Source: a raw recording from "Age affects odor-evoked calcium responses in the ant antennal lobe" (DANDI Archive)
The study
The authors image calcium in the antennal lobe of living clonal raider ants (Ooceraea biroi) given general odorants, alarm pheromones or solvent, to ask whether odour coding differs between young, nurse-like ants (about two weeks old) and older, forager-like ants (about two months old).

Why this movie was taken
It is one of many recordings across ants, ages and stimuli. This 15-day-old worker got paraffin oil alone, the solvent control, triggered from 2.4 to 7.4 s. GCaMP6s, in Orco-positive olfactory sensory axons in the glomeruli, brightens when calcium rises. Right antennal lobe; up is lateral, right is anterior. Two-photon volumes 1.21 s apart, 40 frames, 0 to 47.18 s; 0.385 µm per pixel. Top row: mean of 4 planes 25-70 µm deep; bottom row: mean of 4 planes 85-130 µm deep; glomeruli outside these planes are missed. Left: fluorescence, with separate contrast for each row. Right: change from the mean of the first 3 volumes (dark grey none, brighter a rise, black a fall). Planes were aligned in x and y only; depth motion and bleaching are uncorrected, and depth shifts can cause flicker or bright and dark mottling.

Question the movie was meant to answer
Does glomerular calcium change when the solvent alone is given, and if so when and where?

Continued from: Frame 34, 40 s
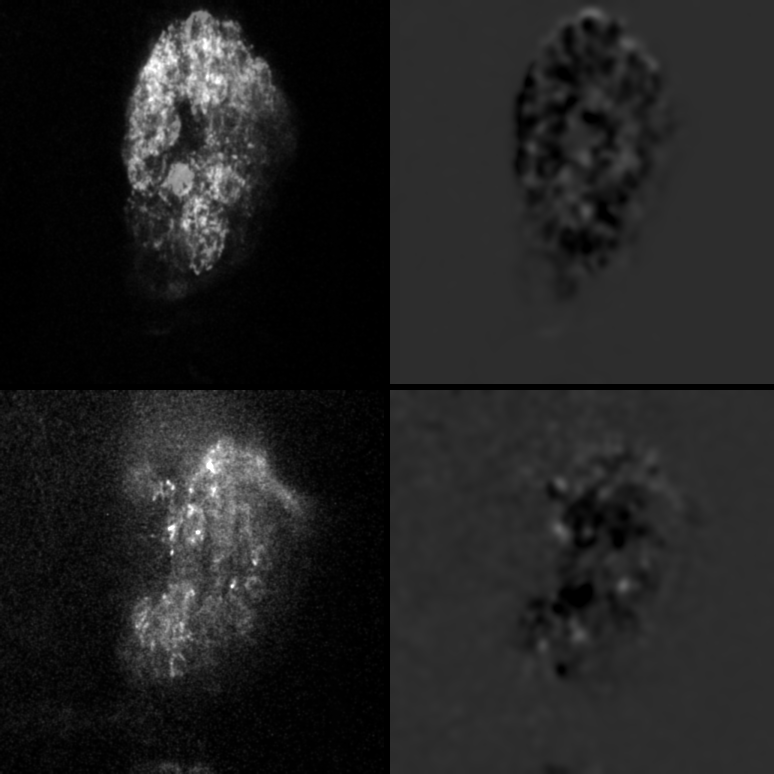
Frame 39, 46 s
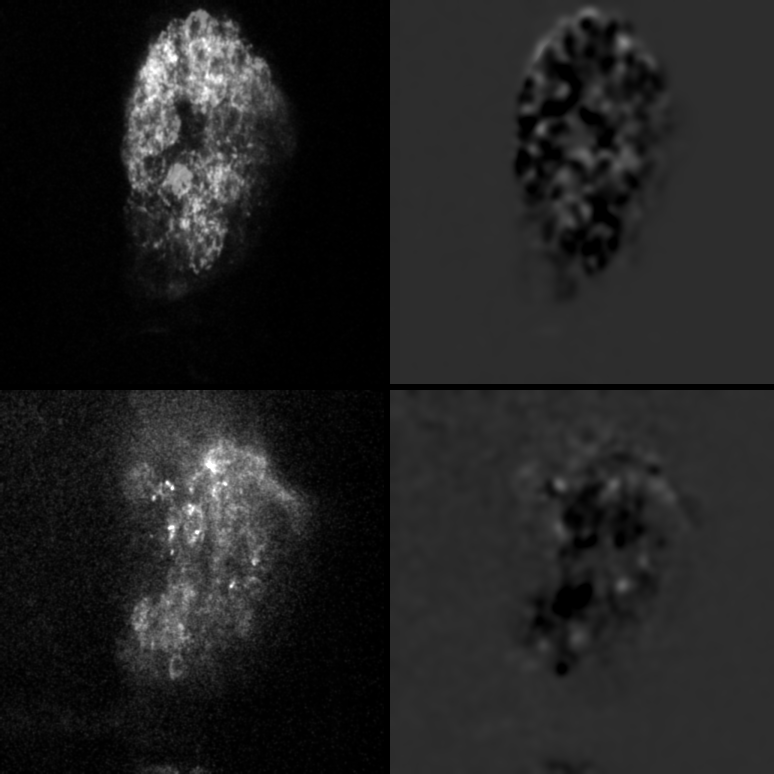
The sensory axons still show no glomerulus-wide calcium rise about 39 s after the pulse, but the superficial lobe shifts abruptly at 41 s. Bright and dark patches sharpen together across it in one volume and stay that way to 46 s, while the average loss holds near 8-10%. Because gains and losses appear side by side and the mean does not move, the lobe has probably settled at a new depth; a calcium change should instead follow glomerular borders. The rimmed glomerulus is blurred in the new view.

The deep planes largely hold the pattern reached by 40 s. The medial loss deepens slightly to about 30% and the mid-lobe loss varies in strength, which supports a lasting depth offset with some bleaching. The small spot anterior to the medial glomeruli also persists, strongest at 41 s. A single calcium transient in GCaMP6s would normally have decayed by now, so a displaced terminal cluster fits better, although sustained local firing remains possible. The most medial strand curls back into an open rim by 46 s.

With the recording nearly over, paraffin oil has evoked no clear excitation in these planes; weak responses of either sign, or responses in unsampled glomeruli, cannot be excluded.

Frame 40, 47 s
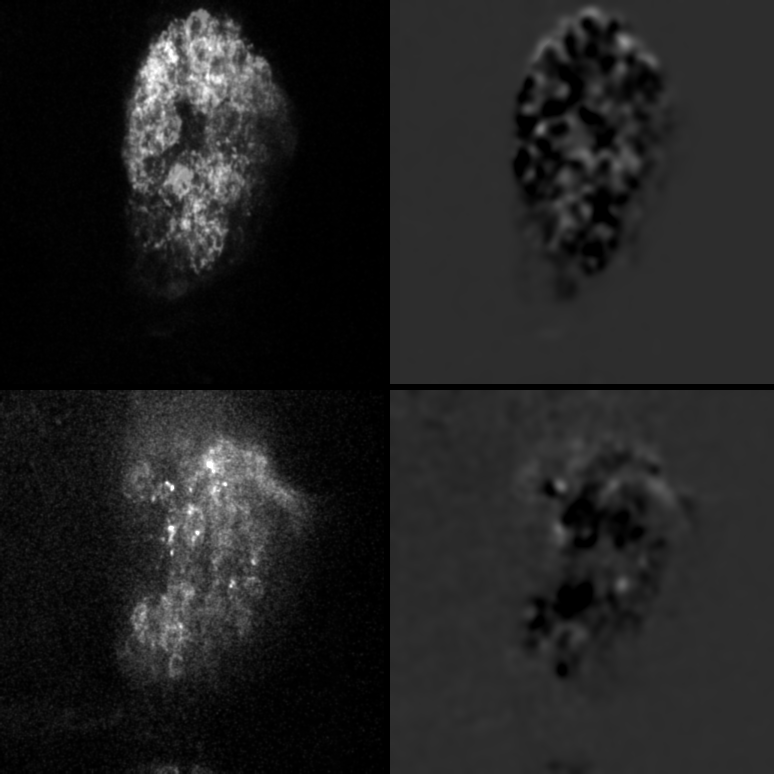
The sensory axons end the recording without a convincing calcium response, nearly 40 s after the solvent pulse. The last volume closely repeats the one before it: the superficial glomeruli keep the mottling set at 41 s, slightly sharper, and the deep medial and mid-lobe losses hold their places, with the mid-lobe loss slightly stronger. The small spot anterior to the medial glomeruli persists too. The most medial rim closes further and nearby small rises rearrange into a faint arc, so the lobe is probably still moving slightly in depth.

Across the whole movie, the one candidate is the deep medial glomerulus that peaked about 24% above baseline at 5 s. It began to rise before vapour could act, shared its peak with neighbouring glomeruli, and swung as far again at 25 and 31 s, so movement probably explains most of it. Neither paraffin oil nor its airflow evoked clear excitation in the sampled planes, but a glomerular rise below roughly 20-30% could hide in this movement. The lobe ends about 8-9% dimmer on average, a loss that bleaching could supply; weak inhibition remains unresolved.

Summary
In this ant, Orco-positive sensory neurons in the antenna send axons to antennal-lobe glomeruli, where GCaMP6s reports calcium in their terminals. In insects generally, neurons sharing a receptor converge on one glomerulus, so a response should brighten whole glomeruli. None clearly did so in answer to the solvent (2.4-7.4 s). One deep medial glomerulus peaked about 24% above baseline at 5 s, but it had jumped between 1 and 2 s, before vapour could act, peaked with its neighbours, and swung by 20-30% again at 25 and 31 s. Two slower things ran through the recording. The average signal sank by about 8-9%, mostly in the first 20 s superficially, as bleaching would produce. Bright and dark patches came and went independently of that average in the superficial planes, while rims of terminals opened, closed or broke up, so the lobe was probably moving in depth, perhaps through haemolymph pumping or muscle contraction. Deep steps at 15 and 30 s reversed within a volume; a superficial shift at 41 s lasted to the end. A tiny deep spot brightened at 28-30 s and repeatedly from 33 to about 42 s, long after the pulse.

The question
Partly answered. Paraffin oil evoked no clear glomerular calcium rise in the sampled planes during the pulse, at offset or later. The deep medial rise at 5 s is the only candidate with suitable timing; movement probably explains most of it, though a small brief response remains possible. Sensitivity is limited: a glomerular rise of about 20% would usually be lost among movement swings, whereas one of 30% would usually stand out. Recordings of the same ant given propionic acid or ethylpyrazine also show no unmistakable glomerular rise in these planes, so they do not demonstrate that a response would have been visible. Decreases are unresolved: the lobe-wide loss here is smaller than in those recordings (15-26%) or in one other solvent-treated ant (18-19%), which favours bleaching over inhibition by the solvent. Airflow is not a trivial stimulus, since clean air both activates and inhibits honeybee glomeruli (PMC8691435). One trial cannot exclude responses in unsampled glomeruli, or establish that solvent is silent in other ants or ages.

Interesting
1. One superficial medial glomerulus is evenly filled while its neighbours are speckled or rimmed, and it keeps its brightness as they dim. Its signal fluctuates far less than equally bright tissue, so it has probably reached the recording's ceiling in at least one plane. A glomerulus in another ant looks equally flat. Resting sensor or calcium may really be high there, but any rise would be hidden. I am fairly confident of the ceiling, not of its biological cause. Repeating the solvent at lower laser power, with a calcium-insensitive marker, would show whether this glomerulus responds.

2. Deep glomeruli show bright rims around dim cores, suggesting that sensory terminals occupy a shell and other neurons the centre. I am fairly confident of the shell, less so of what fills the core. Fixed high-resolution stacks with projection-neuron and interneuron labels would test this.

3. The deep medial glomerulus that peaked at 5 s is worth a repeat. About half of its rise was not predicted by shape changes in the rest of the deep lobe, but similar swings occurred with no stimulus. Confidence that it is calcium is low. Repeated solvent, clean-air and no-stimulus trials with a second, calcium-insensitive fluorophore and finer depth sampling would separate response from movement, and would settle the tiny spot too.

